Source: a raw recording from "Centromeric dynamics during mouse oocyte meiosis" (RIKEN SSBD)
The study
Confocal time-lapses of mouse oocytes in meiosis, concerning SUMO, PIAS ligases, Sgo2 and PP2A at centromeres, and centromeric cohesion.

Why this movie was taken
It is one of several raw recordings of Sgo2-/- oocytes expressing mNeonGreen-PIAS1-CENP-C, in which CENP-C targets the PIAS1 fusion to kinetochores. The collection also has Sgo2+/+ oocytes expressing mNeonGreen-CENP-C without PIAS1. Nobody chose this recording for what it shows. Left panel: fluorescence, a maximum projection of 21 planes 1.2 µm apart; green is the fusion, magenta is not named for this set but is probably H2B-mCherry (chromosomes). Right panel: transmitted light, middle plane only. Field 30 µm, 0.068 µm per pixel in the raw data. 398 frames, about 1.81 min apart, 0 to 717.2 min from the start of recording; the meiotic stage at the first frame is not recorded. 37 frames are missing and black. Depth is lost in the projection, bleaching is uncorrected, contrast is fixed per channel for this movie, and whole-field jumps are probably microscope re-centring.

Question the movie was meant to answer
In an oocyte lacking Sgo2, with PIAS1 targeted to kinetochores, how do the chromosomes and the green signal behave over time?

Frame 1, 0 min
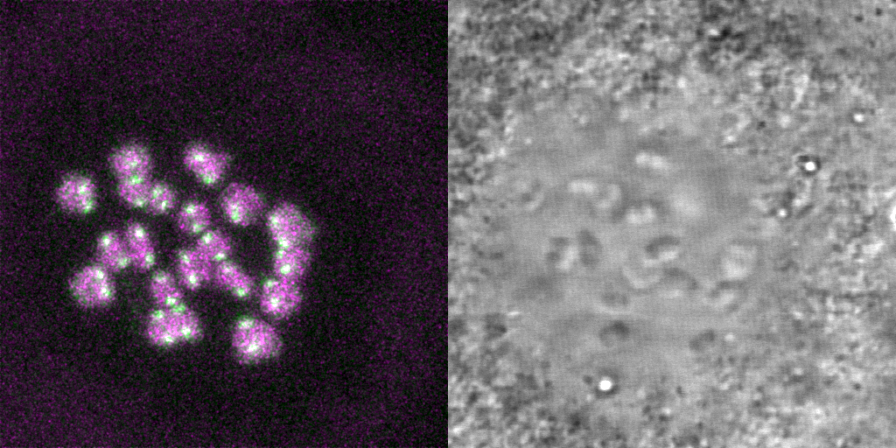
Chromosomes of a mouse oocyte are condensed and individually resolved, most likely as bivalents in prometaphase I. Roughly 20 compact bodies can be counted, allowing for overlap in the projection, which fits the mouse's 20 bivalents. Many carry two or more mNeonGreen-PIAS1-CENP-C foci, often only about 1.5 µm apart, so the fusion is concentrated at kinetochores but no bivalent looks stretched. The chromosomes scatter over about 16 µm with no visible plate, inside a zone cleared of the granular organelles around it. A spindle seen end-on would scatter them similarly in a projection, so the degree of alignment is not settled. Curved and ring-like chromosome outlines there suit bivalents joined by crossovers. No nuclear envelope is evident, so it has probably broken down, and a spindle is probably assembling unseen in the clear zone.

In normal oocytes, microtubules align bivalents; at anaphase I, separase cleaves Rec8 cohesin along the arms and homologues part. Sgo2 recruits PP2A to centromeres, keeping Rec8 there dephosphorylated and uncleaved, so sister chromatids stay paired until meiosis II. In oocytes lacking Sgo2, centromeric and pericentromeric Rec8 also disappear at anaphase I onset [PMC8629431], so sisters lose their link. PIAS1 is a SUMO ligase, here forced onto kinetochores through CENP-C. The recording can show whether these chromosomes align, segregate and keep sister centromeres together; it cannot by itself separate the effect of PIAS1 from that of losing Sgo2.

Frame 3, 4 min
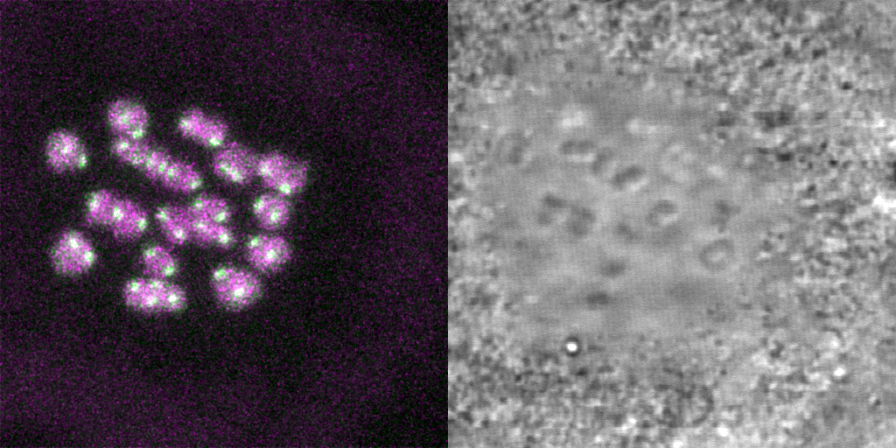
The bivalents are still in prometaphase, being jostled and turned individually without yet gathering into a plate. Their overall displacement of about 3 µm is shared with the surrounding cytoplasmic granules, so it is mostly movement of the oocyte or stage. Beyond that shift, neighbours rearrange by a micron or so: three bivalents in the upper part of the group now lie almost end to end, a chain at one edge has loosened into separate bodies, and an adjacent pair has pivoted.

One upper bivalent now looks longer, with PIAS1-CENP-C foci at opposite ends. Microtubules may be pulling its homologous kinetochores apart, though a tilted bivalent rotating into the projection plane would look the same. Several foci pairs share a similar slant, a possible early spindle axis, but the spindle is unlabelled and many already slanted this way. The foci stay on the chromosomes, and nothing suggests homologues or sisters have separated.

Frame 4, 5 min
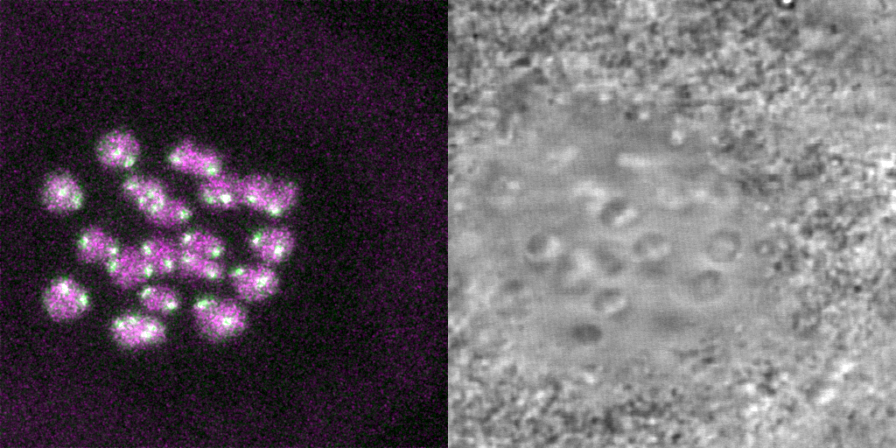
The bivalents remain in prometaphase I, still trading neighbours with no net gathering toward a plate. The group and the clear zone around it moved together by roughly 2 µm, so most of the displacement is again not chromosome motility. Within the group, the end-to-end trio has already broken up: its rounder member now lies clear of the other two, which have slid together and overlap more in projection. One of two adjoining bivalents on the opposite flank has shifted about 1 µm to join the central cluster. Such brief associations fit weak, changing microtubule pushes and pulls, though the spindle is unseen.

Many PIAS1-CENP-C pairs keep the same slant even as their chromosomes move, which modestly strengthens the case for a shared spindle axis. The elongated upper bivalent still holds its end foci about 2.5 µm apart, arguing against a momentary tilt but not proving tension. Homologues remain joined, and the fusion stays concentrated at kinetochores.

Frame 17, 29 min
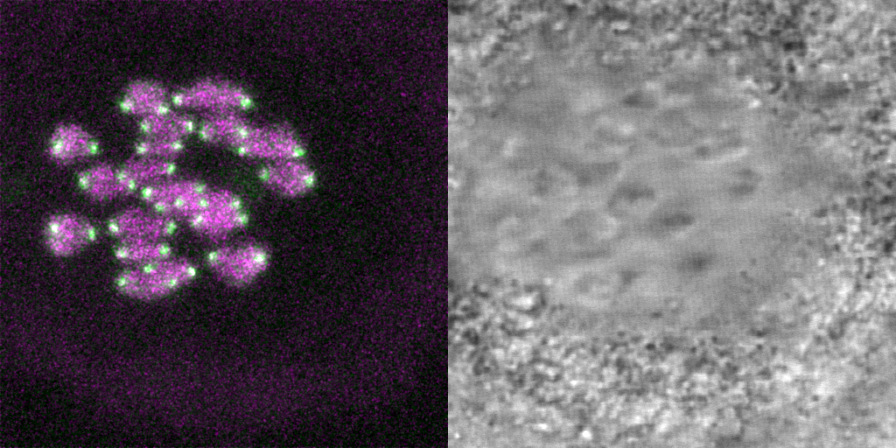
The bivalents have become visibly bioriented: each appears to be pulled toward opposite poles while crossovers and arm cohesin hold its homologues together. PIAS1-CENP-C foci now mark opposite ends of many bivalents, often with chromatin stretched between them. The commonest spacing between paired foci rose from about 1.7 µm at 13 minutes to 2.5 at 22 and 3.1 at 29, and the upper bivalent reached nearly 5 µm. Growing tension is the simplest cause. However, the foci spread together along one axis, which is also what a spindle turning from end-on toward side view would show, so part of the lengthening may be a change of view.

The common axis became clear by 18 minutes, then swung by a few tens of degrees, suggesting that the unseen spindle turns with its chromosomes attached. Many bivalents now lie side by side across this axis, but several remain toward either pole and the group still spans about 17 µm along it, so congression is incomplete and this is still prometaphase I. A faint diffuse fusion-channel patch has also emerged beside the group, outside the chromosomes.

Homologues have not separated, and no clear sister separation is resolved. Sgo2 and targeted PIAS1 therefore cannot yet be linked to any cohesion defect here.

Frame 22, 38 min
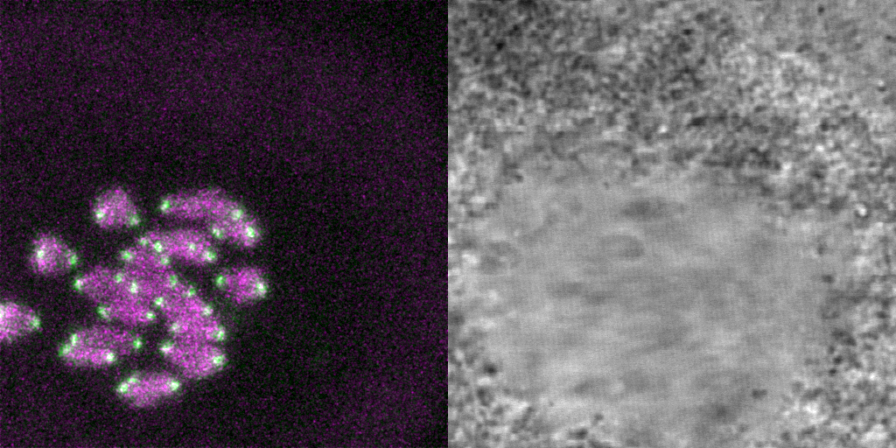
The bivalents are congressing unevenly, still in prometaphase I. Between 31 and 34 minutes the open space inside the group closed as several bivalents moved into a dense central column, roughly across the pole-to-pole axis. PIAS1-CENP-C foci still lie at opposite ends of most resolvable bivalents along that axis, and the long upper one stays stretched to nearly 5 µm, so tension is being sustained.

Not all bivalents follow. Of the stragglers toward one pole, one moved roughly 2 µm farther out relative to its neighbour and is now partly cut off by the field edge. On the opposite side, one bivalent was well clear of the column at 34 minutes, then moved back closer. These excursions suggest unbalanced or changing kinetochore–microtubule forces, as is common in mouse oocyte prometaphase, so they cannot be assigned to Sgo2 loss or targeted PIAS1. The group's 7 µm displacement is shared with the clear zone. Neither homologues nor sisters have visibly separated.

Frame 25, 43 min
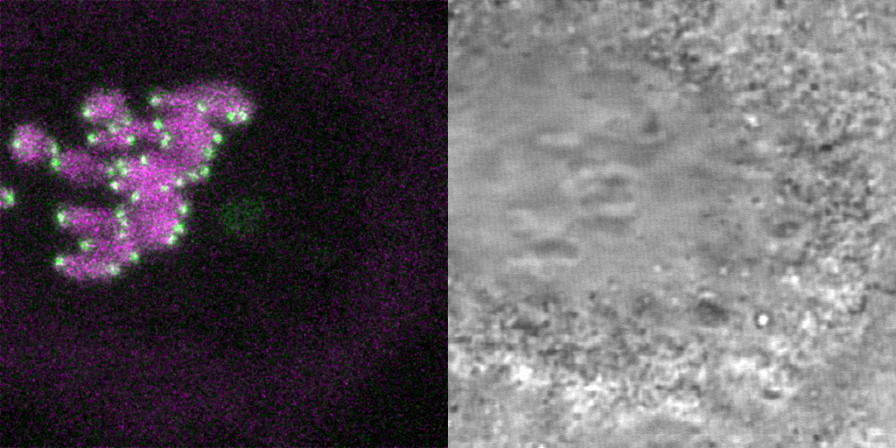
The bivalents are still congressing in prometaphase I, and the central column is tightening, mostly from one side. The bivalent that stood clear of it at 38 minutes joined the upper group by 40 and is now hard to tell apart from its neighbours. On that side, PIAS1-CENP-C foci form a fairly continuous row facing one pole, as expected if bioriented bivalents are being balanced between opposing pulls.

The opposite flank remains ragged. The stragglers have not visibly come in, and only a kinetochore of the outermost one is still in the field; two lower bivalents also sit offset toward that pole. The long upper bivalent stays stretched to about 5 µm, so cohesion still resists tension, with no visible homologue separation.

A diffuse, roughly 3 µm patch of fusion-channel signal, until now largely hidden against the chromosomes, has come clear off the aligned side. It could be a non-kinetochore pool of the fusion, perhaps near a pole, or autofluorescence. The group's 7 µm displacement is again largely shared with the clear zone.

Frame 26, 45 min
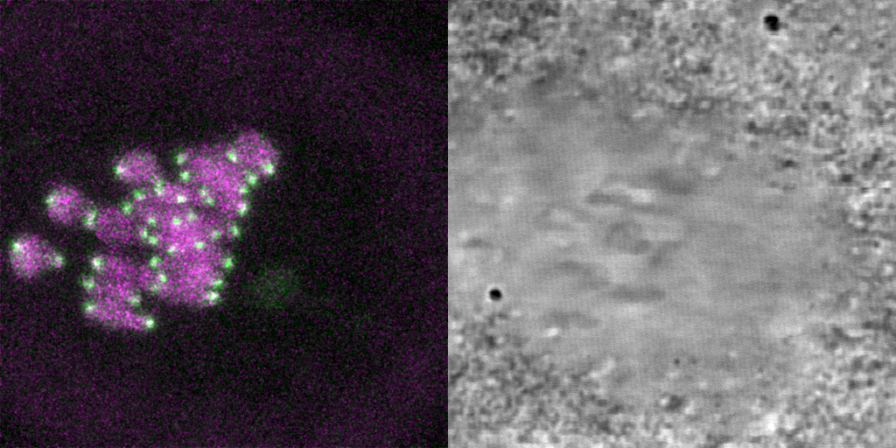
The bivalents remain in prometaphase I, with one pole-facing edge held steady while the opposite flank keeps shifting. PIAS1-CENP-C foci along the aligned side keep their row, suggesting balanced attachments there. The outermost straggler, now fully in view, carries foci at opposite ends about 2.8 µm apart, so it is an intact bivalent. Its inner end has come roughly 1 µm closer to its neighbour, a possible start of congression, though similar excursions have reversed.

The two lower bivalents have moved about 1 µm toward the middle of the group but not inward along the spindle axis; their foci still project toward the stragglers' pole. The upper long bivalent now looks more like two overlapping bodies, so its earlier 5 µm stretch may be overestimated.

The faint diffuse fusion-channel patch travelled roughly with the group, as did the clear zone, so it probably lies within the oocyte. Neither homologue nor sister separation is resolved.

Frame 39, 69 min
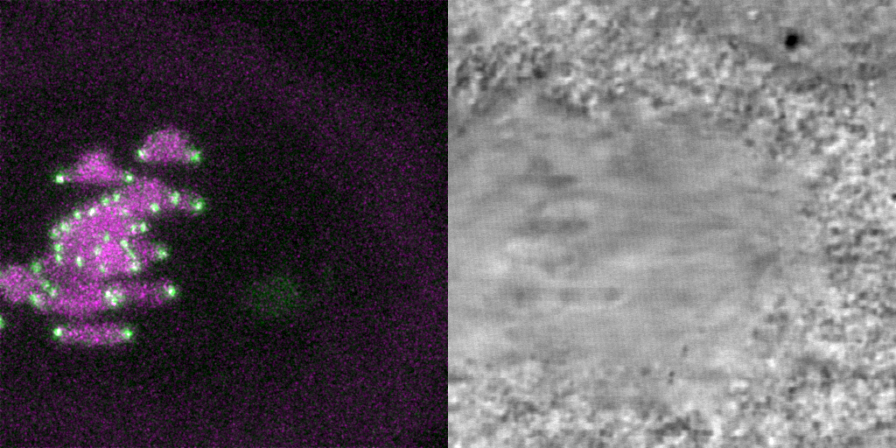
The bivalents are being drawn into line by stronger bipolar pulling, but the plate remains incomplete, so this is still prometaphase I. More of them now lie as parallel bars with PIAS1-CENP-C foci at opposite ends. The lowest bivalent keeps its foci 4 to 4.7 µm apart throughout, supporting sustained tension against intact cohesion. Its axis had already turned by 58 minutes, whereas the upper bivalents swung into the same direction mainly after 65. Faint streaks in the clear zone follow this axis and are probably spindle fibres.

Two upper bivalents now sit apart from the main group, chromatin bulging outward between their foci. They are probably bioriented at the spindle's edge, with kinetochores pulled poleward and arms left outside. At least one straggler persists toward the far pole, partly out of field.

The diffuse patch's gap from the nearest kinetochores roughly doubled to 7 µm, so it does not travel rigidly with the chromosomes. Spindle lengthening could explain this if it marks a pole, but that is unproven. Neither homologue nor sister separation is resolved.

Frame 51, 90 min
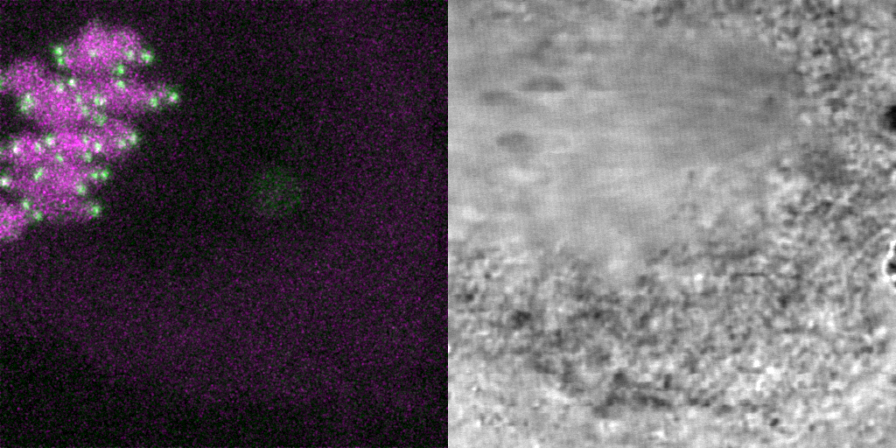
The bivalents remain in prometaphase I, now oscillating along the spindle axis rather than holding a plate. At 72 minutes most had drawn into a compact column with fairly even pole-facing edges, the best alignment so far. By 79 individual bivalents had slid a micron or two toward either pole, including the lowest one, and the edges stayed ragged afterward. Its end foci nevertheless remained about 4.5–5 µm apart, so bivalents appear to move as intact, bioriented units as pulling forces fluctuate.

One straggler seems to merge with the lower group by 76, and chromatin of another abuts it by 87. Both are less certain because the field edge cuts off that flank.

The diffuse patch is now about 9 µm from the nearest kinetochores. However, the spindle streaks converge well to one side of it, making a pole less likely than suggested earlier. Some end foci look double, but overlapping bivalents could explain that; neither homologue nor premature sister separation is resolved.

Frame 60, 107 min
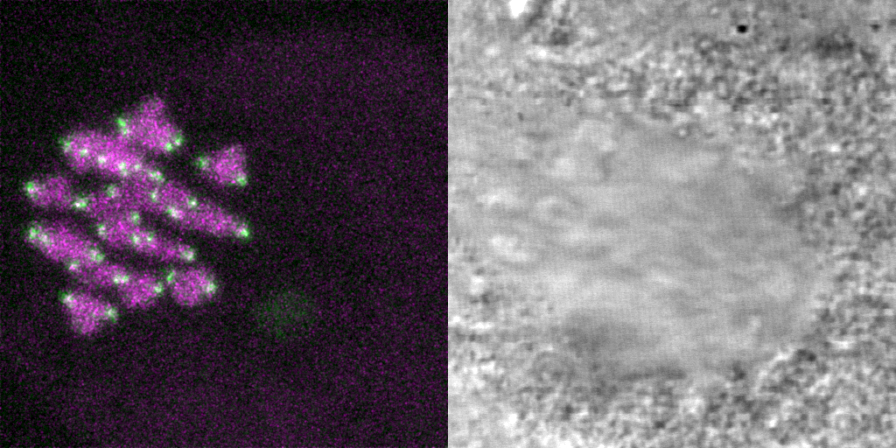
The bivalents no longer line up in even rows along the spindle axis, probably in part because the spindle has begun to tip out of the image plane. They lay in tight parallel rows until about 101 minutes. By 105, bivalents on the side that had earlier held an even edge stood clear, including an upper and a lower one displaced 1–2 µm toward that pole. Each isolated body carries PIAS1-CENP-C foci at opposite ends (about 3 µm apart in the upper), so these are whole bivalents, not homologues parting.

The commonest spacing between paired foci fell over the same minutes from just over 4 to about 3.5 µm, and the diffuse patch's gap from the nearest kinetochores fell from 9 to about 5 µm. Foreshortening of a tilting spindle would do both, and would also make bivalents from the near and far sides of a plate look displaced toward the poles. Unequal microtubule pulls could still have moved some of them, so whether this is late prometaphase I or metaphase I cannot be settled.

With the far flank back in view, an outlying bivalent there also has foci at both ends, supporting intact arm cohesion. The whole array and the spindle streaks turned by about 15°, mostly after 98 minutes, so the spindle probably rotates with its chromosomes attached. Some end foci look briefly double, but no sister separation is established.

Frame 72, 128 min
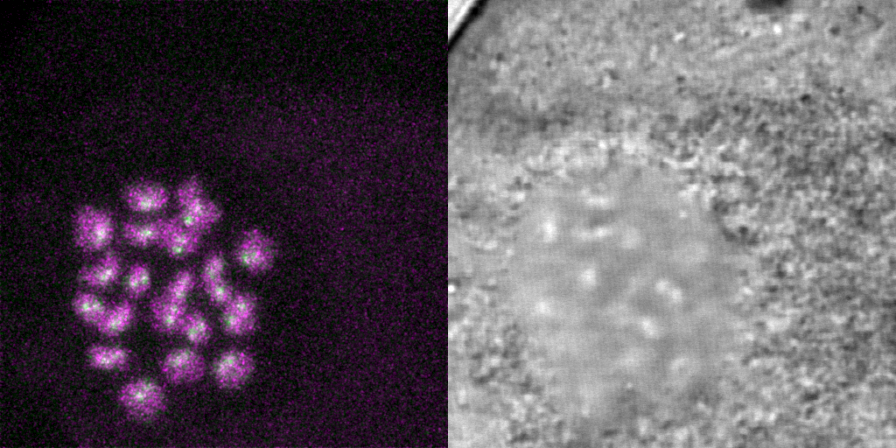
The spindle has tipped until it probably points almost straight at the viewer, so the bivalents are now seen along the pole-to-pole axis. They showed foci at opposite ends until about 121 minutes, with the array swinging back some 20° by 117. Then the pairs of PIAS1-CENP-C foci closed together throughout the group, from about 3.4 µm at 117 minutes to 2.7 at 121 and 1.2 at 125, and by 128 most bodies look compact with foci near their middles. The bivalents kept their relative places and the array kept its 13–15 µm breadth, as expected of stretched bivalents viewed end-on.

The organelle-free zone agrees: it shrank from roughly 23 to 16 µm across and became round, and its fibre streaks faded from 117 and then vanished. The diffuse patch closed in on the chromosomes by 123 and was hidden by 125, which fits a structure lying along the spindle axis.

Sudden microtubule loss could also let bivalents recoil, but no treatment is recorded and it would not by itself carry the patch inward across the projection. It is not anaphase: about 20 bodies remain and no chromosome group has parted. No sister separation is resolved.

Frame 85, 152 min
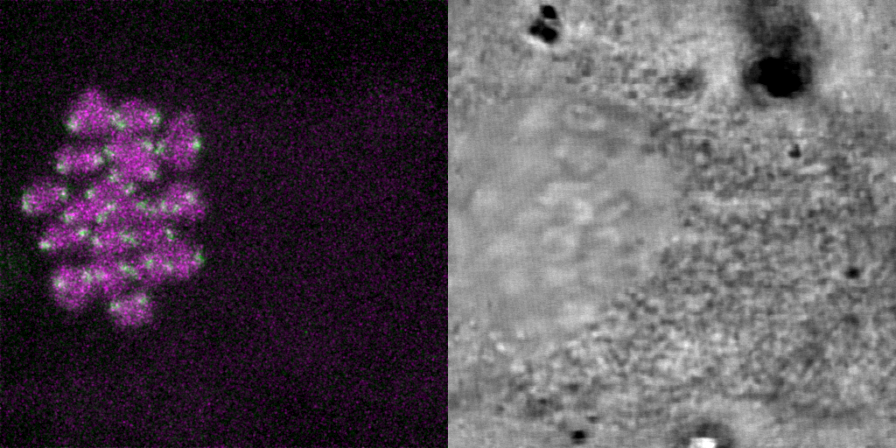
The spindle is turning out of its end-on position, so the bivalents' biorientation is coming back into view. At 128–132 minutes PIAS1-CENP-C foci sat near the middle of many compact bodies, as if the kinetochores of stretched bivalents were superimposed in depth. From 134 minutes they spread apart together along one axis, from about 1.2 to 1.8 µm by 141 and 2.6 by 152, while neighbours largely kept their order. A rebuilt spindle would probably have needed longer, and been less uniform, in re-establishing biorientation.

By 152 the bivalents overlap as near-parallel bars with foci at opposite ends. Their 2.6 µm spacing remains below the earlier 4–5 µm, so the spindle is probably still tilted, though weaker tension is possible.

A diffuse patch reappears from about 135, but on the opposite side of the chromosomes from the one that disappeared, while nothing returns on the former side. Either the spindle kept turning past the end-on position, bringing the same patch out on the other side, or this is a second patch near the other pole; a faint one was briefly visible there at 119. The direction of the turn therefore cannot be told. Homologues remain joined in late prometaphase or metaphase I, and sister separation is not resolved.

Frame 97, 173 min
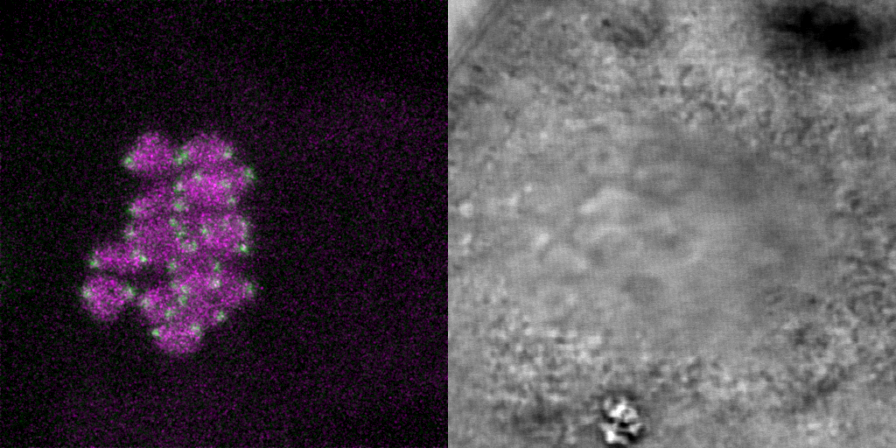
The spindle is turning further toward side view, so the bivalents look more stretched and the array narrower. Their shared axis rocked by 10–20° by 163 minutes, then swung back by about 25° by 170. Afterward, the clear zone extended several micrometres beyond the chromosomes toward one pole, and the diffuse patch's gap from the nearest kinetochores on the other side grew to at least 5 µm. Both fit a spindle lying flatter or lengthening, though the transmitted-light plane may also have changed.

An upper bivalent that had stood clear until 166 minutes joined the group by 170. The main column is now about 8–9 µm wide, with two lower bivalents outside it, toward the diffuse patch. Each keeps PIAS1-CENP-C foci at opposite ends, now about 2.8 and 3.4 µm apart. Because the commonest spacing, about 3 µm, is still short of the 4–5 µm seen in side view, the spindle is probably still tilted, and a tilted plate would look wider and more ragged than it is. Late prometaphase I and metaphase I therefore both remain possible. Neither homologue nor sister separation is resolved.

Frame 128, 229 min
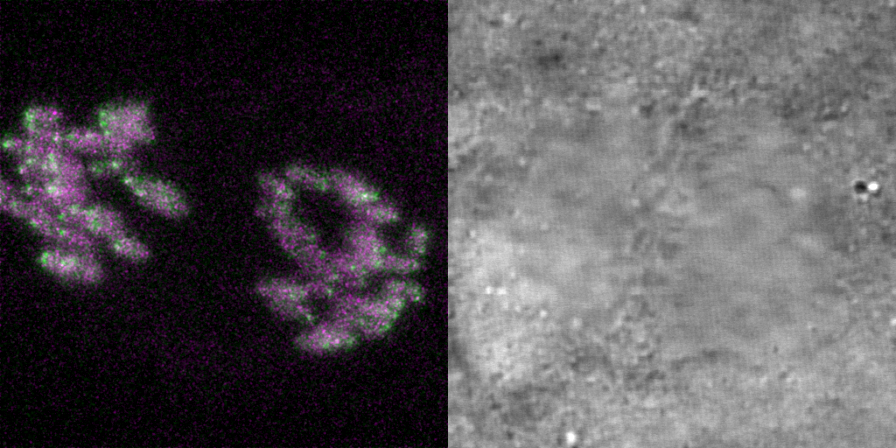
Anaphase I has begun: arm cohesin has probably been cleaved by separase, letting homologues move to opposite poles. The bivalents still had PIAS1-CENP-C foci at opposite ends at 215 minutes. Their array looked wide along the axis, but foci only 3–3.7 µm apart suggest a tilted spindle, so incomplete alignment is not established. At 217 the chromosomes loosened and the end foci resolved into closely spaced points, and by 220 slimmer chromosomes had split into two uneven groups about 10 µm apart centre to centre; by 229 this had grown to at least 18 µm, with one group partly out of field. Some still trail inward, including one roughly 5 µm long with fusion signal toward its pole-facing end, as expected if the kinetochore leads. The opposite group surrounds an open centre, probably a tilted view of chromosomes around its pole.

At 220–222 the cell edge beside the nearer group was notched and bulging, which suits the cortical protrusion known to start during anaphase in mouse oocytes [PMC6168559].

The diffuse patch was last clear at 215 and was gone by 217. From 219 the fusion's signal over chromatin rose, roughly doubling relative to the chromosome label by 229, so its foci stood out less. Falling Cdk1 activity may allow wider binding, though that is a guess; CENP-C without PIAS1 spreads in the same way at anaphase in a Sgo2+/+ oocyte of this study. Slender bodies and double foci also appear there, so neither shows lost sister cohesion, and paired and single chromatids cannot yet be told apart.

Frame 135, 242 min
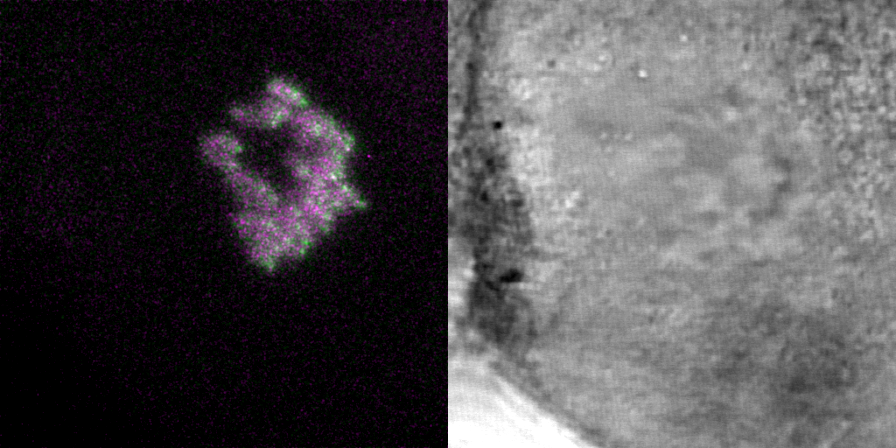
The oocyte has carried anaphase I into late stages and is probably starting cytokinesis. The gap between the facing edges of the two chromosome groups grew from about 5 µm at 229 minutes to 11 µm at 238, roughly 0.7 µm per minute, before the other group left the field. That widening is relative movement, consistent with spindle elongation.

Granular cytoplasm already lay between the two clear zones at 229 and had narrowed to a line by 237. By 238 a dark boundary stood in this gap, and by 242 a notch of cell-free space adjoined it, as expected of a furrow cutting off the first polar body. The group that left view had been nearer the notched cell edge at 220–222, whereas granular cytoplasm lies on the far side of the remaining group, so the departed group is probably the polar body's.

The remaining chromosomes keep their ring but are packing into a more continuous mass, probably around one pole. PIAS1-CENP-C foci mark tips jutting from the side away from the furrow, so kinetochores still lead. Bodies now overlap too much to tell sister pairs from single chromatids, leaving the Sgo2 question open.

